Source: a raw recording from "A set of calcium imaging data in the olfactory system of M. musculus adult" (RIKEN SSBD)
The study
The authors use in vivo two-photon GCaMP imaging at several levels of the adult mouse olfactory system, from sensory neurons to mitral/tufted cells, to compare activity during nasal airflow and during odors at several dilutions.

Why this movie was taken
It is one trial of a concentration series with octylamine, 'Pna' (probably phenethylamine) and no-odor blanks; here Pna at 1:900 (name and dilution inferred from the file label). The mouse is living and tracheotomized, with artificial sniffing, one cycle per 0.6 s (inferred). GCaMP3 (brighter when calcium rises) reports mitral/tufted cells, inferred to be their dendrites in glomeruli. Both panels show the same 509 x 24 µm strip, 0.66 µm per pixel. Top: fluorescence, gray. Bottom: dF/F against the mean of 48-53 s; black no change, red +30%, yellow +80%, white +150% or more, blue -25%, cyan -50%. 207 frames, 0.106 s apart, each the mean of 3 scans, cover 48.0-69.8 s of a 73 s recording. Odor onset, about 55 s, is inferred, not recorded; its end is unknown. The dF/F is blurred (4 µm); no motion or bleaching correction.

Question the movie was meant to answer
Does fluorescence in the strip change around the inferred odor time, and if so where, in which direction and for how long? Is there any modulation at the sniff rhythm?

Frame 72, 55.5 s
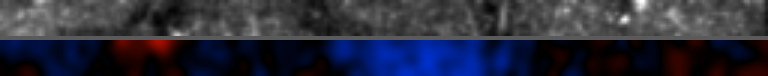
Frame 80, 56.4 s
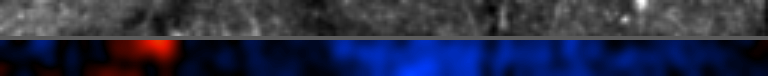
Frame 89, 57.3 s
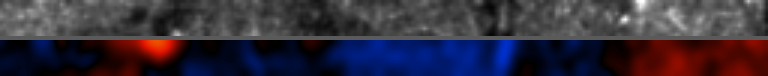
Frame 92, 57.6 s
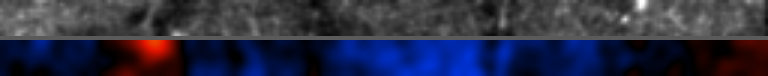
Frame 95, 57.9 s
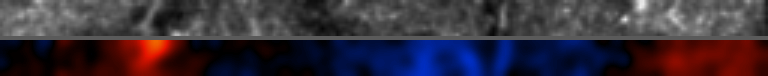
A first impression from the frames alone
Central glomerular tufts lose both mean calcium and sniff rhythm for about 6.5 s, then recover abruptly. Seen: from about 55.2-55.5 s the center sits near -14 to -18%, with swings of about 2% instead of about 6%, until 61.9 s. It then jumps to about baseline within roughly 0.2 s, where passive relief might look gradual. A no-odor trial of the same strip (earlier notes) has a shallower loss with its rhythm intact. Inference: the loss may have two parts, a flow- or valve-linked drop in mean and an odor-specific block of airflow-driven input. Established from other work: suppressed mitral/tufted calcium usually goes with reduced glutamate input, so odor may silence the mechanically driven sensory input itself, rather than acting through lateral inhibition.

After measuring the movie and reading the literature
Odor dims and steadies an airflow-pulsing bulb patch
During about 6.5 seconds of odor, one patch of mouse olfactory-bulb output dendrites dims and loses about three quarters of its sniff-by-sniff pulsing, and across five single trials the trials that dim more also pulse less, with weaker pulsing in several neighboring patches too.

What cannot be tested comes first: no valve times, repeated blanks, sensory-axon images, receptor block or calcium-independent label exist here. Everything below is one mouse, one field, five single trials.

Mitral and tufted cells pulse with sniffs without odor, thought to be partly mechanosensory (PMC7378796). The central patch, probably one glomerulus, does so before odor: 6.4% at 0.598 s. From about 55.3 s its mean falls to -15.6% and its rhythm to a quarter, while the far right keeps its rhythm. So sniffing continued. But the loss is not confined to the center: 5 of 6 regions lose some rhythm, the center and the thin process beside it most.

Artefacts are unlikely as the whole story. No frames repeat and shifts are at most 0.1 px. The black-clipped gray panel keeps 67% of the level but 24% of the rhythm. The three-scan averaging passes 95% of such a rhythm throughout; the color scale does not create the floor. The 48-53 s reference and undeducted detector offset affect the size of the drop, probably understating it.

The 'abrupt recovery' is the first returned sniff: 16.5% against baseline rises of up to 15.8%. The mean returns about two-thirds of the way at once, and the rest over about 3.5 s.

The center dims in 5 of 5 movies, including the only blank; rhythm falls to 0.3 or less in 3 of 4 odor trials. Mean drop and remaining rhythm have the same order in 5 of 5 (r = 0.993; at least 0.991 leaving out any trial). Octylamine 1:100 reaches a flat level near -20% and does not recover by 69.8 s. This is seen; a graded withdrawal of ongoing drive is my inference.

Several measurements go against a simple single process. The line predicts 1.29, not 1.0, at no drop, so some 4-5% of dimming comes without rhythm loss. Left and mid-left patches lose rhythm in Pna but gain it in the blank. Mean and rhythm also covary in other patches, partly through excitation. Map agreement weakens after controlling for brightness (0.26-0.80). The first reader's two-part idea, a shared mean drop plus odor-dependent rhythm loss, therefore stays open (about 0.35), as does carry-over odor in the blank.

The site is unknown. Published glutamate imaging favors reduced excitatory input (PMC8059884); a preprint favors bulb inhibition (PMC11908152). Weak Pna suppresses more than weak octylamine although visible neighbors are less excited, but unseen glomeruli may inhibit.

Suppression and variable sniff coupling are known, and the probable source paper could not be opened. I score this as a clear new case of a known kind.

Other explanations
1) Two parts: a flow- or valve-linked mean drop shared with the blank, plus an odor-dependent rhythm loss (first reader). For: the intercept of 1.29; the blank dims with 72% of its rhythm; left and mid-left lose rhythm in Pna (0.79/0.60 and 0.59/0.42) but gain in the blank (1.33, 1.16). Against: one ordering fits 5 of 5 center trials. About 0.35; not separable with one blank.
2) Focus shift or lateral motion. Against: shifts at most 0.1 px here; gray level 0.60-0.68 with rhythm 0.02-0.27 in the 3 strongest trials. Weak points: the left ROI mean is steady in Pna900 (+0.1%) but falls 2-4% in the other three odor trials; texture correlation in Oca100 falls to 0.70, so structure changes there. About 0.05.
3) Sniff pump stops. Against: the far right keeps its rhythm in 5 of 5 movies (fraction 1.07 or more). A partial flow or valve change is not excluded, since 5 of 6 ROIs lose rhythm here: contributor about 0.5, sole cause about 0.1.
4) Odor carry-over or solvent in the blank. For: its center drops and right-center rises 8-9%. Against: no large left-process response. Unresolved.
5) Blood-flow dimming. Against: onset within about 0.2 s, rhythm lost far beyond the level. About 0.03. It remains untested without a calcium-independent label.
6) Lateral inhibition. For: strongest neighbor excitation (Oca100) goes with deepest loss. Against: Pna8100 (far right +12%) suppresses more than Oca8100 (+67%). Unseen glomeruli cannot be excluded.

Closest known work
All opened only at passages found by keyword.
Nearest: PMC8059884. Glutamate plus calcium imaging of M/T dendrites: suppressive calcium responses nearly always come with glutamate suppression, and respiratory coupling varies with odorant. Left as new: mean and airflow rhythm measured together in one suppressed patch across doses and a blank, reaching a flat rhythm-free level in one trial.
PMC11908152: M/T glomeruli decreasing with concentration, attributed to bulb inhibition; no sniff-rhythm measure in the passages read.
PMC7378796: no-odor sniff-locking, partly mechanosensory; no odor-driven loss in the passages read.
PMC6597857: artificial inhalation and suppression of M/T cells, whose detection depends on baseline activity; 0.25 Hz.
PMC7335155: inhibitory responses in sensory-axon glomeruli; cites Inagaki et al. 2020 (not opened).
PMC3610170: sniff-locked M/T dendrites; no suppression result in the passages read.

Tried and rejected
Tried: repeats, registration, texture; off-frequency null and far-right positive control; two-frame rises; leave-one-out, all-ROI comparison, brightness-controlled maps, gray-panel check, color limit and averaging.
Rejected: pure gain loss at the gray-panel level (expected 0.67, observed 0.24); stopped sniffing; recovery straight to baseline; color-scale floor (Oca100 center pixels reach -33%, scale goes to -50%); 3-scan averaging (passes 0.949 of a 0.6 s rhythm, same before and during odor).
Withdrawn from my first version: that the loss is local, and that a single process makes two parts unnecessary.
Not testable: see best explanation. Iwata 2017 searched for, not found; 8 searches used.

